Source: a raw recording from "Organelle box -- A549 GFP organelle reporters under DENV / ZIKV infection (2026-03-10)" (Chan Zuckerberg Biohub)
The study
Live A549 human lung adenocarcinoma cells, each well carrying one GFP-tagged organelle marker, were imaged in 3D every 6 h on a spinning-disk confocal in two uninfected wells, one Dengue-virus well and one Zika-virus well. Filming began a few hours after virus was added to the infected wells; no dose is given.

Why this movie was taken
It is one field from uninfected control well A4, a baseline for the infected fields with the same marker (31 uninfected, 16 Dengue, 16 Zika). Nobody chose it for what it shows. Left: GFP-tagged SLC3A2, a plasma membrane marker, as a maximum projection that may not span the whole cell depth, shown with gamma 0.7; the brightest parts can saturate. Right: label-free phase reconstructed from brightfield, one plane. Contrast is fixed across the set. Scale 0.353 µm per pixel. There are only 4 frames, at 0, 6, 12 and 18 h after the first, so cells can move, divide or detach unseen between them. Bleaching, drift and focus are not corrected. Fields of one well may overlap and are not independent replicates.

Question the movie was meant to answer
Without virus, what do the cells' number, shape, position and contacts, and the SLC3A2 signal, do over 18 h, if they change at all?

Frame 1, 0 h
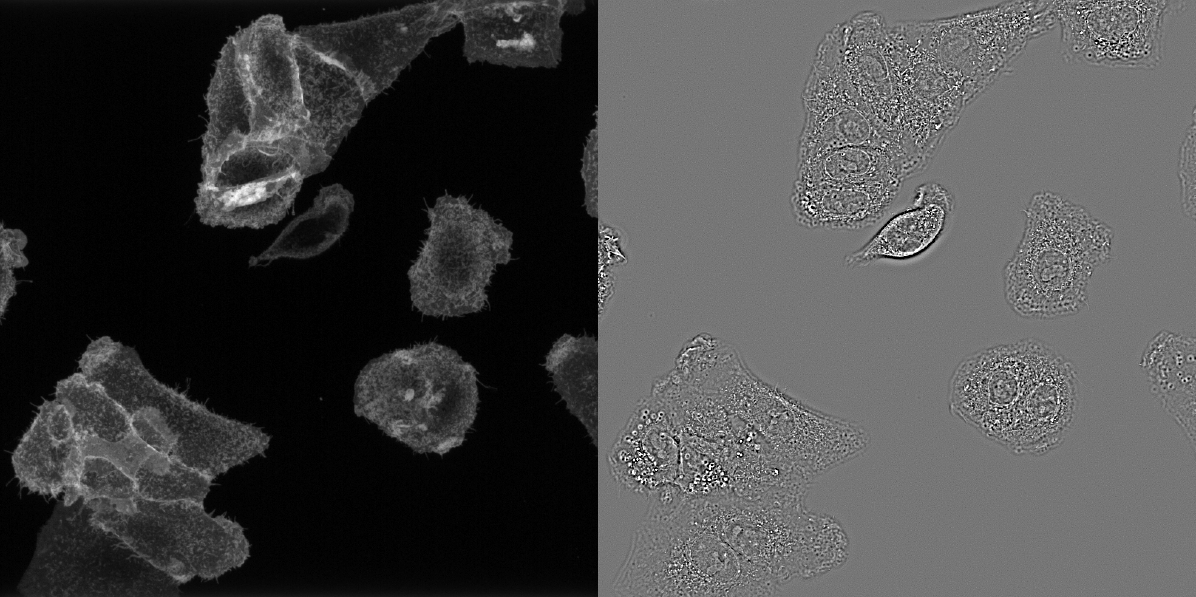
These are A549 lung adenocarcinoma cells, epithelial-like cells that adhere, crawl, divide and build loose islands on the substrate. SLC3A2 (CD98 heavy chain) is known to escort amino-acid transporters such as LAT1 to the plasma membrane and to bind β1-integrins, linking nutrient uptake to adhesion. Here its GFP tag reports where surface membrane lies and how much is stacked in the projection. The virus-free series asks how far growth, crawling and regrouping alone reshape cells and signal over 18 h, the baseline for judging infection.

At the start the culture is sparse, with two multicellular islands, several single cells and much open substrate for spreading. SLC3A2 outlines the cells, covers their surfaces with fine texture, probably microvilli and small ruffles, and extends into hair-like filopodia or retraction fibres at free edges. It is brighter along contacts, where two membranes adjoin, and in a patch on the upper island that is probably folded or overlapping membrane. Signal differs between neighbours, with one cell beneath the lower island very dim, suggesting unequal expression. Most cells are flat with visible nuclei; the spindle-shaped cell beside the upper island is compact and strongly refractile, so less spread and perhaps migrating. A rounded unit holds two nuclei, either one binucleate cell or two tightly apposed daughters.

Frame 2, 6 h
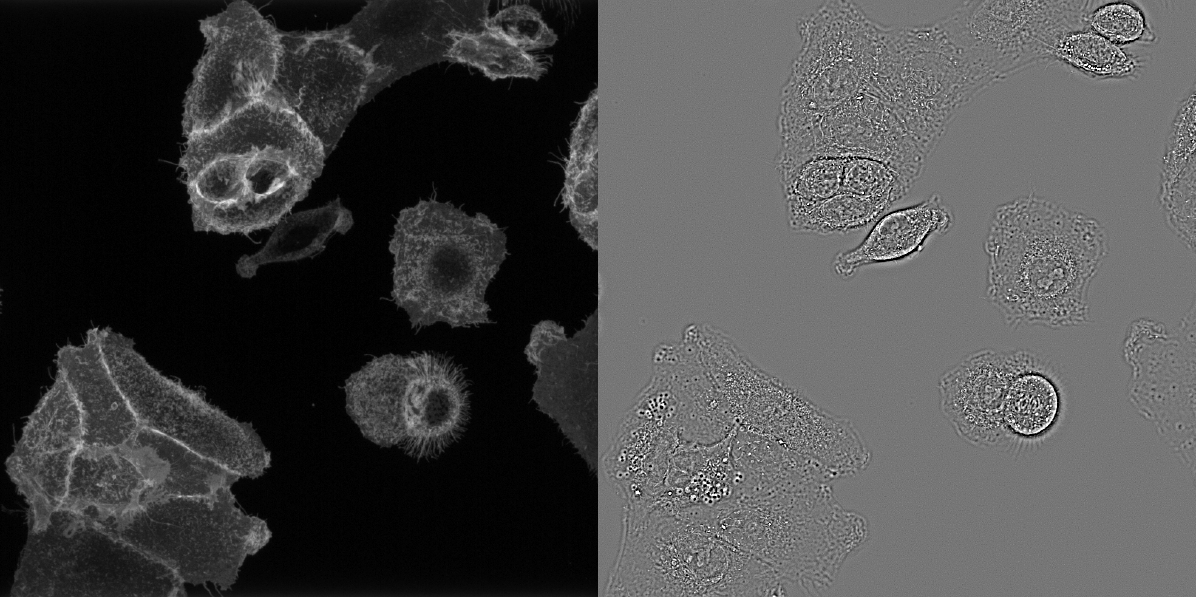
The culture is proliferating while its cells spread and rearrange. The two-nucleus unit now reads as two apposed cells, not one binucleate cell: one partner stays flat, while the other has become a smooth, refractile sphere about 20 µm across, ringed by SLC3A2-positive retraction fibres. This is probably mitotic rounding, in which focal adhesions disassemble, cortical tension rises and thin membrane tethers remain on the substrate (PMC9106588). No nuclear outline remains, and the parallel bars at the sphere's centre are probably condensed chromosomes. Without a DNA marker the mitotic stage is unknown and detachment is less likely but not excluded.

Two compact, refractile cells lie where a single flat cell sat beside the upper island, and a similar pair replaces the oval cell within it. Both are probably recent daughters still respreading, though no division was caught. Strong SLC3A2 around the island pair fits steep, adjoining membranes; the former bright patch has largely reorganised.

The lower island has flattened and its contacts form longer, clearer seams, suggesting maturing junctions. The flat single cell has spread from about 1,200 to 1,500 µm². The spindle cell has barely moved relative to its neighbours, weakening the idea that it is migrating.

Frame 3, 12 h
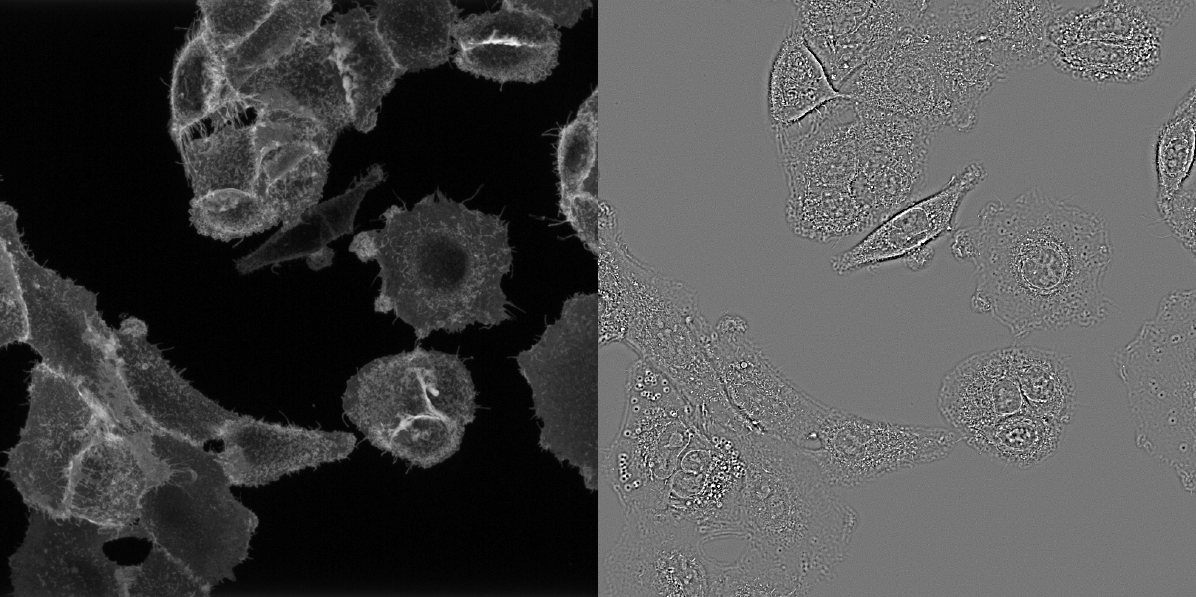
The culture keeps dividing and respreading while its islands stay fluid. The rounded cell and its flat partner have become a three-cell cluster, each cell with its own nucleus, split by a Y-shaped SLC3A2 seam. This supports mitotic rounding and argues against detachment, though division itself fell between frames. Both compact pairs have flattened side by side, the outer one sharing a bright, straight contact, as expected if daughters re-adhere after division.

The lower island weakens my earlier reading of maturing junctions: its long seams have given way to broad, fringed bands, probably overlapping lamellae, and gaps have opened. Its cells have slid past one another as others joined from the left, and a tapered cell, possibly a daughter of the former elongated edge cell, now reaches the three-cell cluster. In the upper island, SLC3A2-positive strands bridge a new gap beside a contracted, refractile cell, probably contacts or retraction fibres under tension. The flat single cell protrudes toward the spindle cell, which has lengthened.

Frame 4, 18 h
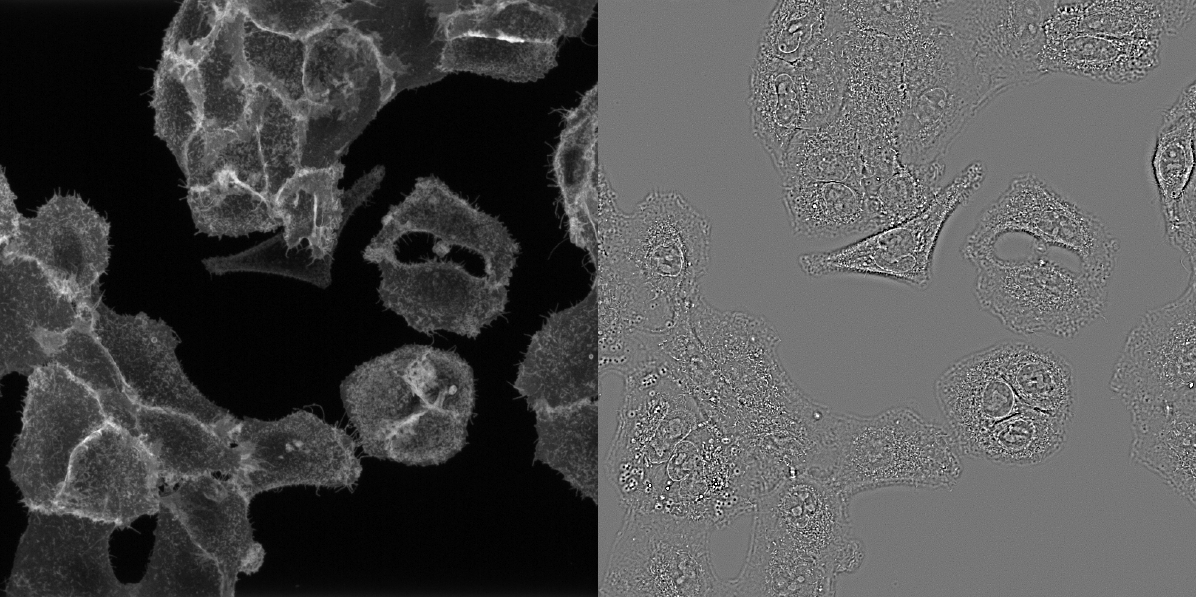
The culture keeps adding cells while its contacts both reseal and part. The flat single cell has been replaced by two, probably daughters, joined at their margins around a cell-free space. A rough SLC3A2-rich knob about 5–6 µm wide sits on one daughter and divides this space, meeting the other through short filopodia. It is too broad for a simple intercellular bridge, which starts at 1.5–2 µm and thins (PMC9730121), so it is more likely a ruffled or blebbing protrusion. A small dense granule beside it could be a midbody remnant. A new seam also crosses the large flat cell at the field edge, where either another division or a neighbour's arrival could have placed it.

The upper island has closed its gap and its refractile cell has flattened, so that retraction was transient. At its margin a nucleated, ruffled cell now extends fingers over the spindle cell, which has broadened into a triangle but stays dim, consistent with persistently low expression. In the lower island, narrow seams have partly replaced the broad overlaps, yet the hole between cells has roughly doubled, to about 250 µm², so contacts seal and open side by side rather than maturing one way. The three-cell cluster holds together.

Without virus, this field shows proliferation, shape change and gap turnover over 18 h, with no obvious widespread cell loss. SLC3A2 still marks surfaces and contacts, and its mean signal over covered ground has edged up by about a tenth, probably helped by crowding and overlap.

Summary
These A549 cells live as a dynamic epithelial-like culture. They adhere and spread, round up to divide, then re-adhere beside their neighbours, while lamellae and contacts are continually remade. SLC3A2 follows the surface membrane, including filopodia and retraction fibres, and looks brightest where membranes adjoin, fold or stand steeply. At 0 h, islands and single cells share open substrate. By 6 h, one cell of a two-cell unit has rounded and lost its nuclear outline, probably in mitosis, and compact pairs have appeared in and beside the upper island. By 12 h, the rounded cell and its partner have become three nucleated cells, and the pairs have flattened. The lower island has gained cells from the side and exchanged narrow seams for overlaps, while gaps have opened in both islands. By 18 h, the upper gap has closed, the lower hole has roughly doubled although some seams there have returned, and the flat single cell has become two. Division best explains most replacements, although no cleavage was caught.

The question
The movie answers partly. Cell number rises, most clearly where two cells become three (0–12 h) and one becomes two (12–18 h), although entry across the field edges also contributes. Cells cover about 33% of the field at 0 h and 56% at 18 h. Before its replacement, the flat single cell spreads from about 1,200 to 1,800 µm² (0–12 h). Shapes cycle between flat and compact. Islands shift and gain cells, whereas the spindle cell and the three-cell cluster stay near their starting places. Contacts open, overlap and reseal. SLC3A2 keeps its surface and contact pattern. Its mean over covered ground is steady to 12 h, then about a tenth higher than at the start; three other uninfected fields rise by 10–21% over 18 h. Crowding, overlap and changing cell membership could produce this, so it does not show rising expression. Saturation is negligible here, but bleaching and focus are uncorrected. One lower-island cell holds two nuclei without a seam between them at 12 and 18 h, so apparent binucleation can occur without virus. Six-hour gaps hide divisions, lineages and brief detachments, and this one field gives no division rate or well-to-well variation.

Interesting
1. The new pair at 18 h is joined at its margins around a cell-free space, divided by an SLC3A2-rich knob 5–6 µm wide. The knob exceeds the 1.5–2 µm of an early intercellular bridge (PMC9730121) and resembles ruffled knobs that the parent carried at 12 h, so a protrusion is likelier than a midbody. A dense granule beside it could still be a midbody remnant. Daughters may therefore rebuild lateral contacts before their facing edges seal. Confidence is moderate; imaging every few minutes with tubulin and CEP55 markers would test it and show whether abscission comes first.

2. Cells in the lower island hold clusters of large, round, refractile bodies from 0 to 18 h, with no matching SLC3A2 structures. They could be lipid droplets, lamellar bodies or vacuoles. Their presence is fairly certain and shows that such bodies need no virus; their identity is not known. BODIPY, LysoTracker and ABCA3 staining would separate these.

3. The spindle cell stays dim and less spread than its neighbours, even after ruffled fingers from the upper island reach over it at 18 h. Above its body the signal is roughly two- to sevenfold below that of the nearby flat cell (0–12 h), although a thick cell may exceed the projected depth. Low SLC3A2 could weaken integrin signalling, but a dim cell below the lower island spreads well, and the tag does not report total SLC3A2. Confidence is low. Antibody staining against spread area, then knockdown and rescue, would test this.

